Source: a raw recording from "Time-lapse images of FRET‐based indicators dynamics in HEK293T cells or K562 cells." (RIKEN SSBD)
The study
Clustered protocadherins are cell-surface adhesion proteins involved in neuronal self-recognition. Donor-expressing and acceptor-expressing HEK293T cells were mixed and imaged 24 h later to test protocadherin binding between cells by FRET.

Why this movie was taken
It is one of a set of one-minute close-ups comparing original with optimized linkers and matched with mismatched pairs. Here one population expresses a γB2γA3 chimera (γB2 with EC2-EC3 from γA3) with mTurquoise2 in EC1, the other γB2 with Venus in EC5; both have optimized linkers and lack the intracellular domain. Top, cyan: donor, 405 nm excitation. Bottom, yellow: acceptor excited directly at 515 nm, not a FRET channel. Both panels show the same 27.6 x 7.2 µm field, live confocal, 60x, one plane, 0.046 µm per displayed pixel. There are 60 frames about 1.03 s apart. Between frames 10 (9.2 s) and 11 (10.4 s) a 515 nm pulse was aimed at an undrawn 2.8 µm circle, about 88% from the left and 40% from the top of each panel. Images are lightly smoothed, with fixed contrast per channel and no drift or fading correction; the brightest acceptor pixels saturate.

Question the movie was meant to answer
Does donor signal at the targeted spot change after the acceptor-bleaching pulse, or not, with this pair?

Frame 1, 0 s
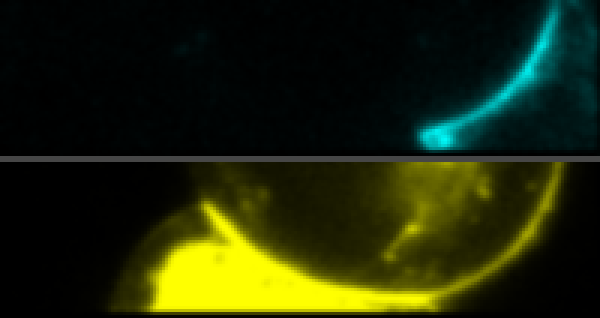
Two living HEK293T cells are pressed together, each presenting an engineered protocadherin on its surface. In other work, clustered protocadherins bind across contacts as antiparallel dimers, EC1 against EC4 and EC2 against EC3, with EC2-EC3 largely setting specificity. Neurons use this selectivity for self-recognition. Here the donor carries γA3 EC2-EC3 and faces native γB2, so the pair should be mismatched. Had they bound, mTurquoise2 in EC1 would lie close to Venus in EC5 and lose energy to it; bleaching Venus would then brighten the donor.

Before the pulse, the donor cell, faintly filled at far right, shows mTurquoise2 concentrated along its border with the rounded Venus cell, whose membrane follows the same curve. The target sits on this shared border. That overlap proves contact, not binding: light microscopy cannot resolve the few nanometres FRET requires. The Venus cell also holds intracellular puncta and haze, probably protein in secretory or endocytic compartments. A second, saturated Venus cell adjoins it, and their border outshines that neighbour's free edge, consistent with matched γB2-γB2 accumulation, though saturation prevents measurement. The bright donor knot where the border ends is probably folded membrane or a protein cluster.

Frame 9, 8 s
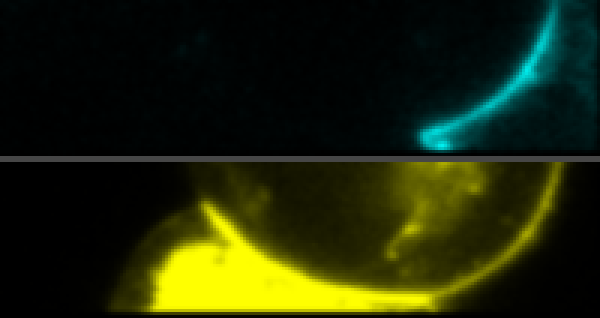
The contact itself holds steady: mTurquoise2 and Venus keep the same curve and roughly the same brightness at the target, so the two cells stay adhered and supply a stable baseline before the pulse. Steady signal at this stage cannot tell us whether the two proteins are bound.

Away from the target, the cells are busy. Inside the rounded Venus cell, a punctum beside the haze goes from elongated to compact and bright, then fades back by 7-8 s. Fainter puncta sit just inside the border from the start, and one there shifts by about 0.8 µm between 5 and 7 s. If it is a single carrier, that speed would suit motor-driven transport along microtubules, though vesicles crossing the focal plane could look similar. The spot-and-tail structure nearby barely moves. These carriers probably shuttle γB2, but neither fusion with the membrane nor internalization is visible.

The donor knot opens from a compact mass into a hook, favouring a mobile membrane fold over a rigid cluster.

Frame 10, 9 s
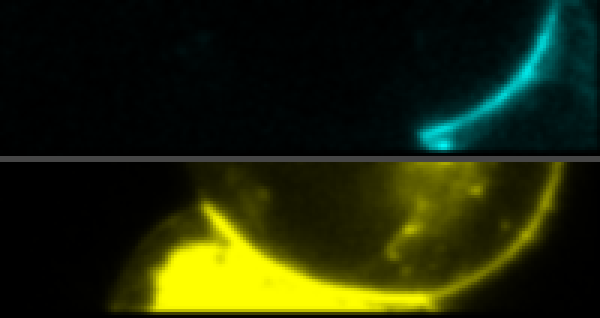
The shared border does not visibly change in this last second before the pulse. mTurquoise2 and Venus still follow one continuous curve through the target at about their earlier brightness, so the cells remain adhered. This makes it the reference for the next frame: a Venus loss there would confirm the bleach, and only a donor rise beyond the baseline flicker would suggest FRET between the cells.

Inside the rounded Venus cell, the faint punctum just inside the border stands out more clearly and has moved only about a quarter of a micrometre. If it is the same carrier seen earlier, it has slowed, perhaps pausing or drifting into focus; it has not visibly reached the membrane. The spot-and-tail compartment stays put.

The donor membrane keeps its hook at the end of the contact, with its two arms slightly more distinct, which still fits a flexible fold.

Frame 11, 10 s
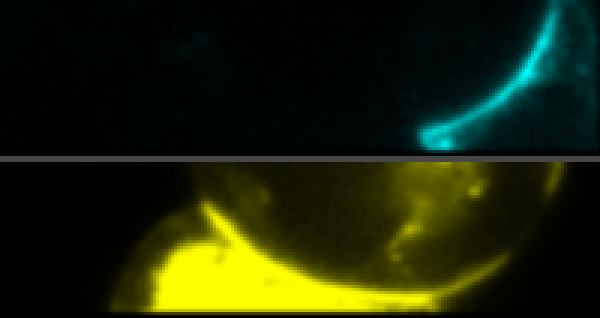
The pulse has destroyed Venus fluorescence on the rounded cell's side of the contact. About 3 µm of its border falls to about 15% of its earlier brightness between two segments that still glow, their ends already tapering and a faint trace of border crossing the gap. mTurquoise2 still follows the same unbroken curve, so the donor cell has not pulled away. The γB2 proteins are probably still there, carrying bleached Venus.

With its acceptor gone, mTurquoise2 at the target steps up to about 5% above its baseline mean, more than any value in the preceding 9 s, while the unbleached border beside it gains about 1%. The border keeps its position and width, so a focus shift is unlikely. This fits slight donor unquenching, far below the 18-27% jumps at matched contacts in sister movies, as expected if γA3 EC2-EC3 does not match γB2. Chance proximity or rare weak binding could give a little FRET; cyan proteins can also brighten after yellow-range illumination alone (PMC3072413), so one small step cannot prove it.

The faint punctum just inside the border also vanishes. It lay within the target, so it was probably bleached rather than transported away. Compartments outside the target remain bright, so the Venus loss is local.

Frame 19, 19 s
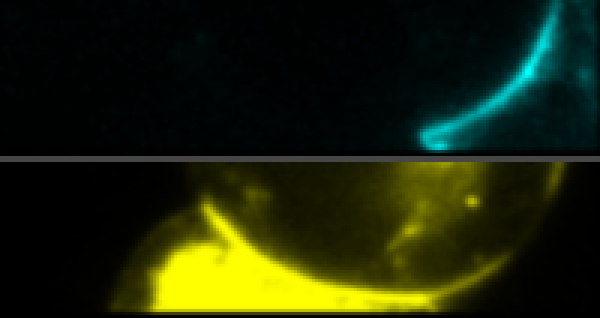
ΓB2 in the membrane is not moving back into the bleached stretch of the contact. The ends of the surviving Venus segments stay where they were at 10 s, to within about 0.1 µm, and the trace of border crossing the gap has not strengthened against the cell interior behind it. The small Venus gain here, from about 15% to 18% of the earlier level, is matched just inside the cell. Intracellular Venus is therefore mixing back within seconds, while the surface pool exchanges far more slowly. Delivery to the gap by vesicles is not visible.

mTurquoise2 at the target keeps most of its small step, about 3% above baseline while the unbleached border beside it sits about 1% below. Its brightest spot there predates the pulse but gained about 5% with the rest. Because Venus is still largely missing, acceptor return cannot be hiding a strong donor rise. At most a little FRET was lost, as expected for a mismatched pair.

Inside the Venus cell, the punctum beside the haze rounds up and moves about half a micrometre, fastest in the first second and then slowly. That deceleration suggests a carrier becoming tethered or confined.

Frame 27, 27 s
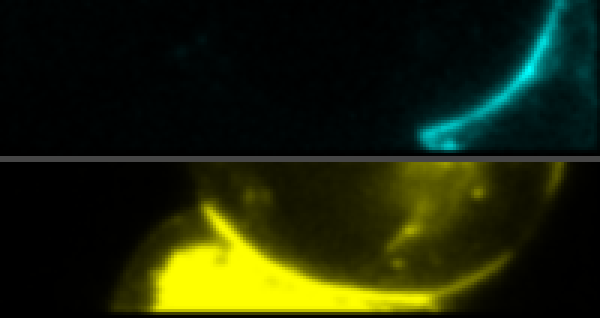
ΓB2 still does not refill the bleached contact. About 17 s after the pulse, the Venus segments end where they did at 10 s and the stretch between them stays near 17% of its earlier brightness. Since these proteins lack the intracellular domain, its cytoplasmic links cannot be holding them. Crowding or interactions among γB2 molecules in the same membrane may slow them. Imaging has dimmed the unbleached border by only a few percent since the pulse, too little to mask substantial return.

mTurquoise2 at the target stays about 2% above baseline while the unbleached border beside it has slipped about 1-2% below, so the small step persists relative to its surroundings. With most Venus still missing, no larger delayed rise has appeared, again fitting little FRET between this mismatched pair.

In the donor fold, a bead on the lower arm brightens at 22-23 s, then dims as it shifts, suggesting membrane sliding or rolling through focus. The Venus cell's punctum hops about half a micrometre between 20 and 23 s, nearly stops, then dims at 27 s, probably leaving focus. This favours intermittent tethering over permanent capture.

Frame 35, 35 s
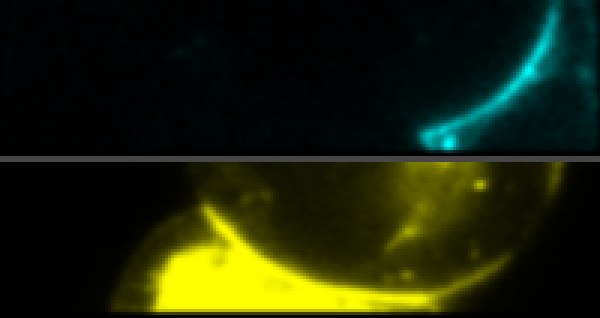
The contact still carries an unrefilled gap in γB2, about 25 s after the pulse. The Venus border remains as a faint trace between its surviving segments, so exchange along the membrane stays very slow. At the target, mTurquoise2 has slipped back to about its pre-pulse level, but the unbleached border beside it has dimmed by about 3%. The slide therefore looks like general donor fading, with the small relative gain kept and no larger rise, still fitting little FRET in this mismatched pair.

The donor's brightest change is the bead on the fold's lower arm, which brightens from about 29 s while staying in place. It lies roughly 5 µm from the target, so bleaching cannot explain it; membrane is probably gathering there or coming into focus.

In the Venus cell, the punctum beside the haze brightens again while moving within about half a micrometre, supporting the earlier focus explanation. Another creeps 0.7 µm toward the contact with the second Venus cell, slow enough for confined drift, without reaching it. A faint spot also shows from about 30 s just inside the border, outside the target, and shifts 0.4-0.7 µm between frames. If it is one carrier, that pace would suit motor-driven transport, with no visible delivery to the gap.

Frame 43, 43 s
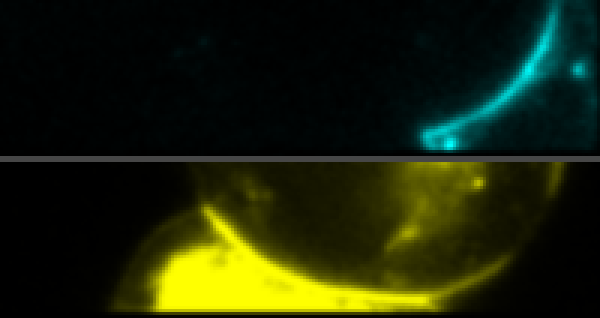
The donor cell now reveals a compartment carrying the γB2γA3 chimera. A spot of mTurquoise2 barely visible at 35 s brightens, becomes compact by about 39 s, and shifts roughly a third of a micrometre toward the contact. It is probably a secretory or endocytic vesicle entering focus or gathering cargo. It remains about 2 µm inside the cell, beyond the bleached target, so its rise is not donor unquenching, and it does not join the membrane.

At the contact, γB2 still has not refilled the gap about 33 s after the pulse. mTurquoise2 at the target is near its pre-pulse level, about 3% better kept than the fading border beside it, so there is still no sign of more than slight FRET in this mismatched pair. The bead on the donor fold stays bright and in place.

In the Venus cell, two carriers come up against labelled membrane. A faint spot forms a bulge on the surviving border below the gap at 36 s and is gone within two seconds. The larger punctum moves onto the contact with the second Venus cell by 41-42 s and is no longer distinct at 43 s. Both could be docking or fusing, or passing out of focus; the membrane's glow hides which. The punctum beside the haze nearly stops, again suggesting tethering.

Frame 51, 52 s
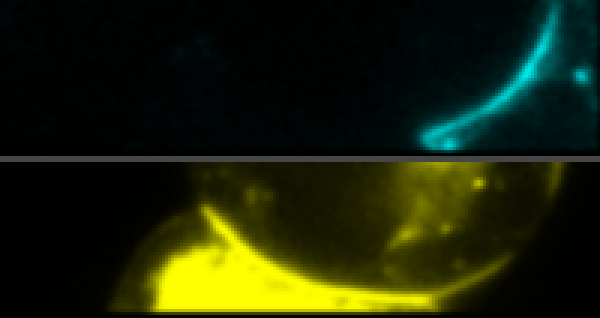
The γB2 gap at the contact persists about 42 s after the pulse. The two surviving Venus segments still taper into a nearly dark stretch. Imaging has dimmed the unbleached border by only about a tenth since the pulse, so fading cannot be hiding much return and lateral exchange must be very slow. Along the target, mTurquoise2 keeps its continuous curve and has faded to 2-4% below its pre-pulse level, in step with the border beside it. Any gain from losing the acceptor remains small, again fitting little FRET in this mismatched pair.

Inside the donor cell, the chimera-carrying compartment stretches slightly at 47-48 s, then shifts about a third of a micrometre, no longer toward the contact. This reversal suggests confined wandering rather than directed delivery. The bead on the donor fold dims from about 47 s without moving, probably through a change in focus or membrane overlap.

In the Venus cell, a punctum appears at the haze's lower edge by 47 s and stays put, probably a compartment entering focus. The older punctum beside the haze also barely moves, supporting tethering.

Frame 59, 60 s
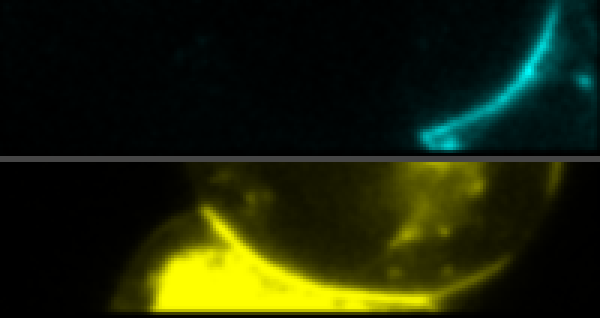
The bleached contact is still mostly empty of fluorescent γB2 about 50 s after the pulse. The gap's ends have not moved measurably since the bleach, and imaging fade is too small to hide a substantial return, so most surface γB2 here exchanges hardly at all within a minute. mTurquoise2 keeps its curve through the target. It is about 3% below its pre-pulse level, but the unbleached border beside it has faded by about 6%, so a relative gain of 3-4% remains. That is little FRET at most, as expected if EC2-EC3 mismatch prevents binding; matched contacts in sister movies gain 18-27% at the pulse, so the assay can report binding.

In the Venus cell, the long-lived punctum beside the haze dims abruptly by 53 s yet stays within about 0.2 µm, probably tilting out of focus or spreading its cargo while still tethered. Faint spots between it and the border change position from 53 to 59 s, then vanish without visible fusion, probably vesicles crossing the focal plane. A compact spot appears below the haze at 56 s and stays. The donor's chimera-carrying compartment dims and wanders slightly, still away from the contact.

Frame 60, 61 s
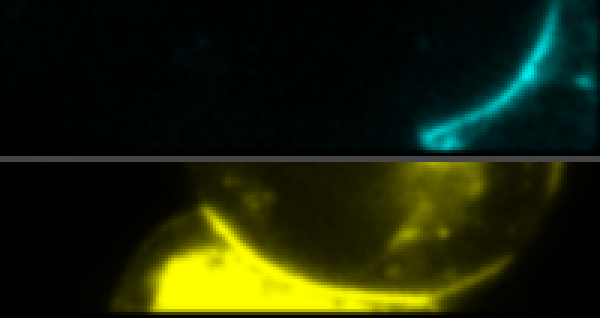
The contact has not visibly changed in this last second. Unbleached γB2 still tapers into a mostly dark stretch of the Venus cell's border about 51 s after the pulse, so the proteins flanking it have not refilled it. mTurquoise2 keeps its unbroken curve opposite the gap, and the two cells remain adhered. With most of the acceptor still missing, the donor at the target is only 3-4% brighter than its fading surroundings would predict. This leaves the reading at little FRET, as expected for a mismatched pair. It does not rule out weak binding, or binding in a geometry that gives poor energy transfer.

In the Venus cell, very faint spots show again between the haze and the border, which fits vesicles crossing the focal plane. One beside the border near the second contact blurs into a slight bulge on the membrane, so a brief touch or docking cannot be separated from a loss of focus. The compact spot below the haze and the donor's chimera-carrying compartment stay nearly in place.

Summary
Two HEK293T cells press together, one presenting the γB2γA3 chimera with mTurquoise2 and the other γB2 with Venus. In other work, clustered protocadherins bind between cells as antiparallel dimers, with EC2-EC3 largely setting specificity (PMC5001838), so this pair should be mismatched. From 0 to 9 s both proteins follow one steady, shared border, which shows contact but not binding. By 10 s the pulse has cut Venus to about 15% along about 3 µm of that border. mTurquoise2 continues unbroken opposite the gap, so the donor cell stayed in place, and it brightens there by about 5%.

The gap's ends then stay put to 61 s. A slight early Venus return, from 15% to 18%, is matched inside the cell, so it reflects intracellular mixing rather than membrane refilling. The donor's small gain drifts down with general fading, but about 3% remains relative to the border beside it. Elsewhere, the donor membrane opens from a knot into a hook by 8 s, and a chimera-carrying compartment brightens between 35 and 43 s. Venus-labelled compartments wander or pause; two reach labelled membrane at 36 and 41-42 s and then disappear, with fusion neither shown nor excluded.

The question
Donor signal at the target changes slightly. Between 9 and 10 s it steps to about 5% above baseline, while the unbleached border beside it gains about 1%. The step is confined to roughly the stretch that lost Venus, and the border's width and position do not change. Over the next five frames the gain averages about 4%. It then falls below the pre-pulse level by 52 s, as the neighbouring border also fades.

The movie answers mostly: there is no large donor recovery. In sister movies, one matched γB2 contact jumps by about 27% and one matched chimera contact by about 18%, while three more contacts of this mismatched pair change by about 0-5%. This fits little or no binding with γA3 EC2-EC3 against γB2. Whether the small step is FRET is uncertain. Chance proximity or weak binding could produce it, but cyan proteins can brighten by 10-15% after yellow-range illumination alone (PMC3072413; shown for CFP and Cerulean, not tested there for mTurquoise2). Donor-only contacts given the same pulse would separate these.

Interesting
1. Surface γB2 does not refill the gap in 51 s, although it lacks its intracellular domain. Unbleached Venus border faded by only about 12% over that time, so imaging bleach cannot hide much return. Matched contacts in sister movies refill as poorly, so the immobility does not report binding between these pairs. Crowding or same-cell interactions may cause it. The gap is clear; the cause is uncertain. Compare FRAP at this contact, at a free edge and with cis-interaction mutants.

2. The donor's fold sits where its contact with the rounded cell meets the second Venus cell, and changes shape within 8 s. Excess membrane may gather at this three-cell junction. I am moderately sure it is a fold rather than a protein cluster. Test with a membrane dye, z-stacks and an actin inhibitor.

3. The Venus punctum beside the haze alternates short moves of about half a micrometre with near-stops from 10 to 43 s, then stays almost in place until it dims by 53 s. This suggests a tethered γB2 carrier, with low to moderate confidence, since focus changes could mimic it. Test with fast 3D tracking, endosome and Golgi markers, and nocodazole.

